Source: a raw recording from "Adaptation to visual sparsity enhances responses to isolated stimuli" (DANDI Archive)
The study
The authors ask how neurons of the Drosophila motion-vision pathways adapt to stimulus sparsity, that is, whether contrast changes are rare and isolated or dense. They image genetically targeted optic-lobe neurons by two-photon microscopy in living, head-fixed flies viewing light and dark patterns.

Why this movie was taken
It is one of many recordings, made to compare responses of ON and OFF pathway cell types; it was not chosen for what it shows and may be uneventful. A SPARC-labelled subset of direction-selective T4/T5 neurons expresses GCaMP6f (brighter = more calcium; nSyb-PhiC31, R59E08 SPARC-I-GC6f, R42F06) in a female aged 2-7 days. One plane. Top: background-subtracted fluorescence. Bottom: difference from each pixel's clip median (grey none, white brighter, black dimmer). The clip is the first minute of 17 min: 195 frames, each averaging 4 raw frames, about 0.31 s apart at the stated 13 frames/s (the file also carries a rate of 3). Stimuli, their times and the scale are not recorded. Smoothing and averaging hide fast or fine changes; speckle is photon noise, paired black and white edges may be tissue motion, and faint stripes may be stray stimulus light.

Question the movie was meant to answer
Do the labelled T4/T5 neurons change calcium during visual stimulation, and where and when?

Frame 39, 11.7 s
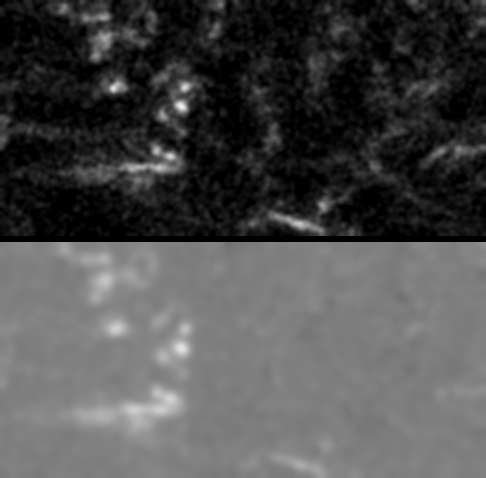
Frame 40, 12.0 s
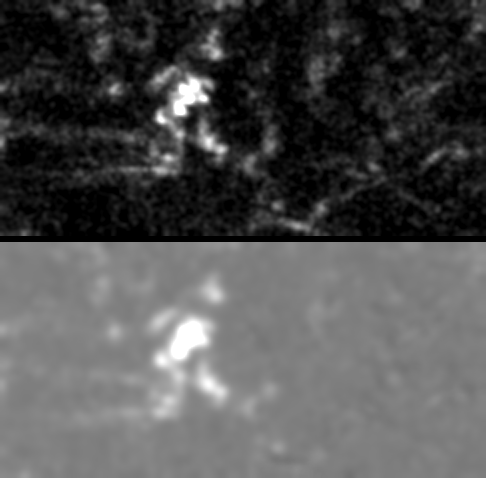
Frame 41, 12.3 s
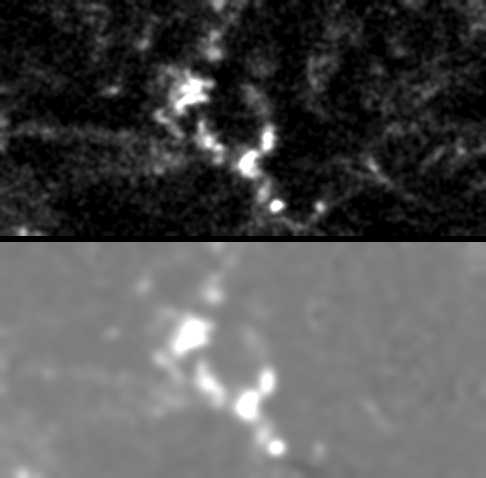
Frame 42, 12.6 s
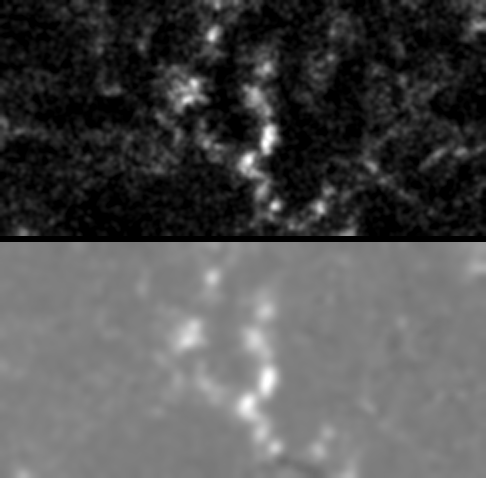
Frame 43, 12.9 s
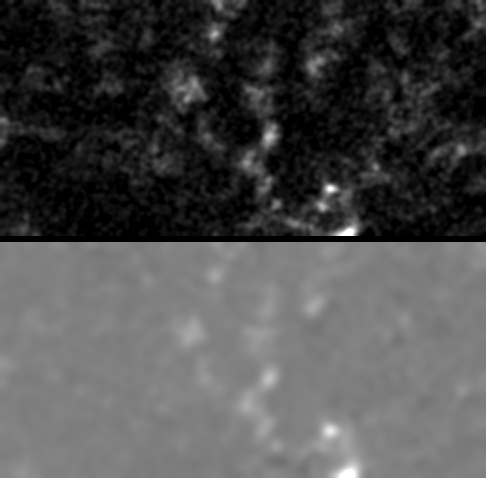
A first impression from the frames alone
Activity may cross the T4/T5 map one way in two runs, then roughly the opposite way in two later runs. Seen: in the first two runs the lead passes from the patch side (12.0 and 24.3 s) to the central upper limb (12.6, 24.9 s), then across the gap (12.9, 25.2 s) and beyond (13.5, 25.8 s). The lags match at about 0, 0.6, 0.9 and 1.5 s. In the third run the edge neurite and bead lead (33.5 s), then the central process (34.8 s), then the patch and horizontal neurite (35.1-35.7 s). In the fourth, an oblique segment far across the gap leads (45.8 s), then a nearer segment (46.2-46.5 s), the edge neurite (46.8 s), and weakly an oblique neurite and the patch on the starting side (47.7-48.0 s). Known from other work: lobula plate terminals are retinotopic. Inference: this is what light and dark edges swept one way and then back would give, and it would explain the order reversal that the notes left open. Together with the noise changes near 10, 24, 34 and 48 s (light, dark, light, dark), it suggests one light and one dark edge per direction. Against it: the far-edge terminal on the patch side fires at 45.8 s, when a returning edge should reach it last; the last steps are weak; lags are limited to 0.3 s sampling; and the pattern was picked after the fact.

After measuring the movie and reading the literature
Fly motion neurons light up in reversible sweeps
In two flies, activity ran across the labelled motion-sensing neurons in one direction in two runs and the other way in a third, as expected if an edge swept across the fly's view and then back, but a fourth run did not reverse and no stimulus log exists to confirm the cause.

What could not be tested comes first. There is no stimulus log, and only one presentation of each run is in the clip, so the cause of the order is inferred. The claim of two opposed pairs of sweeps fails its own test: the fourth run does not reverse, in 2 of 2 flies.

T4 and T5 cells form an ordered map of the visual field, so an edge sweeping across the screen should light them up in sequence and an edge coming back should reverse it. Regions were picked without regard to time and their onsets plotted against position. Near 12 and 24 s activity passes left to right; near 34 s it passes right to left (rho +0.65, +0.75, -0.68). Merged into independent processes the signs hold (+0.56, +0.45, -0.73; 18, 26, 16 processes), as they do for other rise levels, windows and groupings and when any one process is left out, although single runs become marginal under coarse grouping. Ten processes that answered in both the first and third runs reverse their order (-0.88). Eleven shared by the second and third do not reverse significantly (-0.27).

In the fourth run the right-hand processes fire from far right inward, but an upper-left cluster fires at the same moment.

A second T4/T5 fly, rec_16123815, shows the same first three signs (+0.94, +0.75, -0.73; 6, 11, 12 processes) and again no reversal in the fourth (+0.09). No process there answers in both the first and third runs, so it replicates the population order but not a reversal within the same cells. Its background noise, a proxy for screen light, rises and falls as slow ramps at these times, with a noisier version in the main movie. The third T4/T5 movie was not testable. Sweeps of both signs appear in 2 of 3 medulla movies.

Averaging four raw frames blurs timing to 0.31 s but cannot produce lags of 1-2 s or reverse their sign. Tissue shift is below one original pixel in the main movie, and less well excluded in the second.

The best explanation is a light and a dark edge swept one way and a light edge swept back: about 80% for the first three runs. Direction, polarity and cell type are untested.

Nothing here is new biology. The map and edge preferences are established, and the nearest paper, PMC13211874, describes starting T4/T5 recordings with ON and OFF edges in four directions. The source paper was not found in the open collection. What is left is a partial reconstruction of a missing stimulus schedule.

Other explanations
1. D (1 of 4 runs) moves along another axis: in the main fly D follows image y (0.77 by region, 0.83 in 8 processes; best axis 70 degrees). Against: in 815 D does not follow y (-0.26, 6 processes). About 30% for D alone; does not touch A-C.
2. Order by chance among a few cells of mixed subtype and contrast preference. Fits D (8 and 6 processes). For A-C together about 8%: joint permutation p=0.002 or below in 2 of 2 flies, but single runs are marginal at coarse grouping.
3. Different cells answering in each direction, laid out so that order differs without a common map. About 6%: 815 cannot exclude it, as its A and C share no process; against it, 10 shared processes in the main fly reverse (-0.88).
4. Tissue motion or tilt through focus. About 2% in the main movie (shift below 1 original px; single processes brighten). In 815 shifts are larger or poorly estimated (95th percentile 2.2 and 2.6 enlarged px after averaging), so less well excluded there.
5. Stray screen light. About 2%: it is diffuse, the events are confined to neurites and boutons.
6. Spontaneous activity. About 2%: bursts coincide with the luminance ramps in two flies.

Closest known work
Nearest: PMC13211874 (passages opened): T4/T5 recordings always start with ON and OFF edges moving in four directions at 20 deg/s, used to pick axon terminals. Same: T4/T5 calcium imaging with an edge probe first. Differs: another laboratory; the passages read do not plot onset order across the plane.
PMC5582866 (passages opened): columnar retinotopic neuropils, T4 ON and T5 OFF, four layers for four directions, direction selectivity about 0.8. Same: the map and tuning that predict the order. Differs: no sequence across sparsely labelled processes in what I read.
PMC7069908 (passages opened): review; T4 answers ON edges, T5 OFF edges.
PMC5047565 (passages opened): regional response maps by direction in R42F06; area, not timing.
PMC8371135 (one caption passage opened): T5 receptive fields; not timing across the plane.
Left as new: only this recording's order and inferred schedule; no new biology.

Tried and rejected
Mirrored luminance ramps as a sign of opposite directions: too noisy to decide. Main-movie ramp times are contaminated by neural signal; times rest on 815. Off-ramp control windows: 0, 0, 5 and 0 processes in the main movie (the five at 39-44.5 s give +0.6, not interpretable) and 1, 0, 1 and 5 in 815 (rho 0.0). 709 had no usable schedule. Mi1 794 shows mixed and weak slopes. Tight windows leave 3 or fewer processes for D in 815, uninformative. Left and right cannot be compared between flies; only relations within a fly were used.
Processing: averaging 4 raw frames limits timing to 0.31 s and smoothing merges neighbours, so sub-frame lags and exact speeds are not claimed. Neither can create lags of 1-2 s or a change of sign, since both act equally on all runs. Subtracting the clip median adds one constant per pixel, and background subtraction one constant per frame; neither orders onsets across space. The excerpt shows one presentation of each run, so repeatability within the fly is untested. A single plane may hide cells that would fill or break the order.

